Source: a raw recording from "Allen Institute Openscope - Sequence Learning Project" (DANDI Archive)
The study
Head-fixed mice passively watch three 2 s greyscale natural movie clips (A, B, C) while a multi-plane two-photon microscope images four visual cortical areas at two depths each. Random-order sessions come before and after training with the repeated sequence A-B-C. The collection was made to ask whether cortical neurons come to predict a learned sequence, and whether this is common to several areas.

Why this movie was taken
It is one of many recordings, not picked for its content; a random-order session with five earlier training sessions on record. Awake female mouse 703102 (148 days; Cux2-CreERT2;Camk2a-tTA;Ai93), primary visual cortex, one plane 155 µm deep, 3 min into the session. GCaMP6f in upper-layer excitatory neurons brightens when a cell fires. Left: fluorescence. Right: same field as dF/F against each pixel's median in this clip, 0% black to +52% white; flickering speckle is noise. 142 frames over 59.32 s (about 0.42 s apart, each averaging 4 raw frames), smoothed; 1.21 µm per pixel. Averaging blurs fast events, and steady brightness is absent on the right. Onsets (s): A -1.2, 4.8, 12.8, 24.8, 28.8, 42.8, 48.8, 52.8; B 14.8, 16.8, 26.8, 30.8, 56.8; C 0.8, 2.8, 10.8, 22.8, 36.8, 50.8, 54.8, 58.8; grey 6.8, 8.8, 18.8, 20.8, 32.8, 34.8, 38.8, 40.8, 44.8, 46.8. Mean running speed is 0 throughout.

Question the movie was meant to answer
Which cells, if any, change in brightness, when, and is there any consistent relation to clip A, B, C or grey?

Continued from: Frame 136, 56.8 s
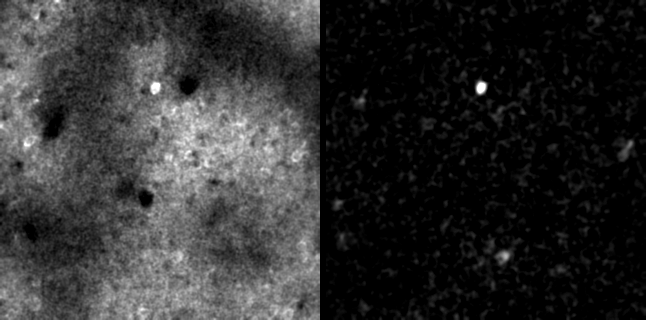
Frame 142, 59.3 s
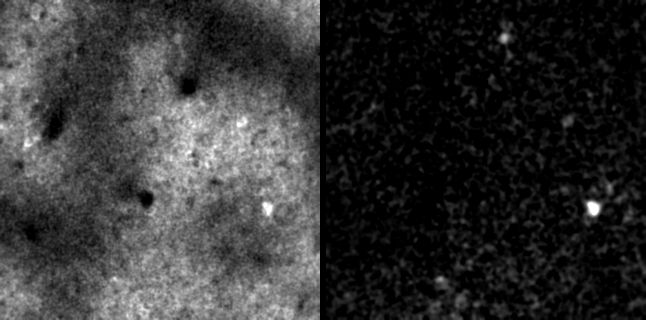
Firing passes rapidly between neurons as B plays and C returns, and most of these cells have fired at the same phase before. The neuron beside the upper vessel is faint by 57.2 s and at baseline by 57.6 s, as expected after its late-C burst. The left-edge soma is raised at 56.8-57.2 s, as B starts, and the left-side soma fires at 57.6-58.1 s, 0.8-1.3 s into B, and is gone by 58.5 s. Each has now responded to all five B showings, though not always strongly.

Two neighbouring somata right of the upper vessel fire one after the other at 58.1 and 58.5 s. The second, with a lower-border soma that saturates at 58.5 s and a lower-left one, also fired late in B at 32.4 s, and this late-B trio was active at 16.4 s too, the lower-border cell only weakly. An elongated soma in the brightest tissue fires at 58.9 s, probably too soon for C to have driven it.

At 59.3 s, 0.5 s into C, the early-C neuron saturates, its seventh response in eight showings. Overall, a sparse set of neurons follows particular moments of A, B or C, each with variable gain, while another set is active in grey. One random-order minute cannot show prediction.

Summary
Layer 2/3 pyramidal neurons combine visual drive with recurrent, feedback and inhibitory input. When they spike, calcium enters and GCaMP6f brightens, then fades as it is cleared. In this stationary mouse most neurons showed nothing detectable; in this mouse line, population imaging misses most events of one or two spikes (PMC8060029). The visible few fired brief bursts, many at fixed moments of a clip.

The neuron beside the upper vessel fired late in all seven C showings that ran that far, from 1.2-1.6 s after onset (2.1, 4.2, 12.2, 24.0, 38.3, 52.2, 56.0 s), and never began firing at other times. Other cells followed early C, end of C, and parts of A and B. This matches reports that V1 cells answer natural movies in sparse, well-timed episodes with variable gain (PMC8397750).

Grey did not silence the cortex: a recurring set fired with lags of about 0.6-3.5 s, some for over two seconds. This could be a blank-screen preference or internal activity that clips suppress. It had stopped once C was playing near 23 and 37.9 s but wound down without a clip at 48.0-48.8 s. Tissue fluorescence fell about 3% during every A, perhaps lower neuropil activity.

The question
Yes, many changes are tied to a clip and its phase. Of the 50 strongest sites, 21 follow clip and phase more closely than shuffled stimulus orders allow (p<0.01; about one expected by chance).

C: the vessel neuron (7 of 7); its lower-right partner (6 of 7, missing 12.2 s); an early-C cell about 0.5 s in (7 of 8, missing 11.4 s, weak at 23.6 s); a lower-middle end-of-C cell (7 of 7, weak at 53.0 s). B: a left-edge cell at onset and a left-side cell 0.8-1.3 s in (both 5 of 5, with weak showings). A: two lower-right cells 0.2-0.9 s in (each clear on 5 of 7). Grey: the soma 37 µm above the vessel neuron, strong in four of five grey runs and faint in the other, but with varying lag.

Two other recordings of this field, six days earlier and one day later, support the clip responses: the vessel neuron answered 9 of 9 and 9 of 10 C showings and the left-side cell 10 of 10 and 6 of 7 B showings, neither answering another clip at that phase. The grey preference is less secure, since that cell fired strongly in one of five short greys the next day. Prediction cannot be tested in this minute.

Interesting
1. Two cells 37 µm apart behave oppositely: one follows late C, the other fires in grey (8.4-10.5, 19.8-22.7, 40.0-42.5, 45.4-48.4 s). Close neighbours may receive different balances of visual and internal input. Fairly sure of the contrast, unsure of the cause. Extract each cell's trace over the full session, with pupil and face movement, and test clip, luminance and arousal as predictors.

2. Two late-B cells about 270 µm apart fire strongly together on some B showings (32.4, 58.5 s), weakly paired at 16.4 s, and fail together on others (18.5, 28.2 s). A shared gain, such as arousal, or a connection could explain it. Moderately sure of the pairing. Compare their trial-to-trial correlations over the session and against pupil size; holographic stimulation of one would test for influence on the other.

3. A winding process brightened without a visible soma at 7.6-8.0 and 33.7-34.1 s, both about 1 s into grey. An out-of-plane cell that prefers grey or local dendritic calcium could explain it. Low confidence, with two events in five grey runs. Faster imaging at several depths, with the process traced to its soma, would test this.

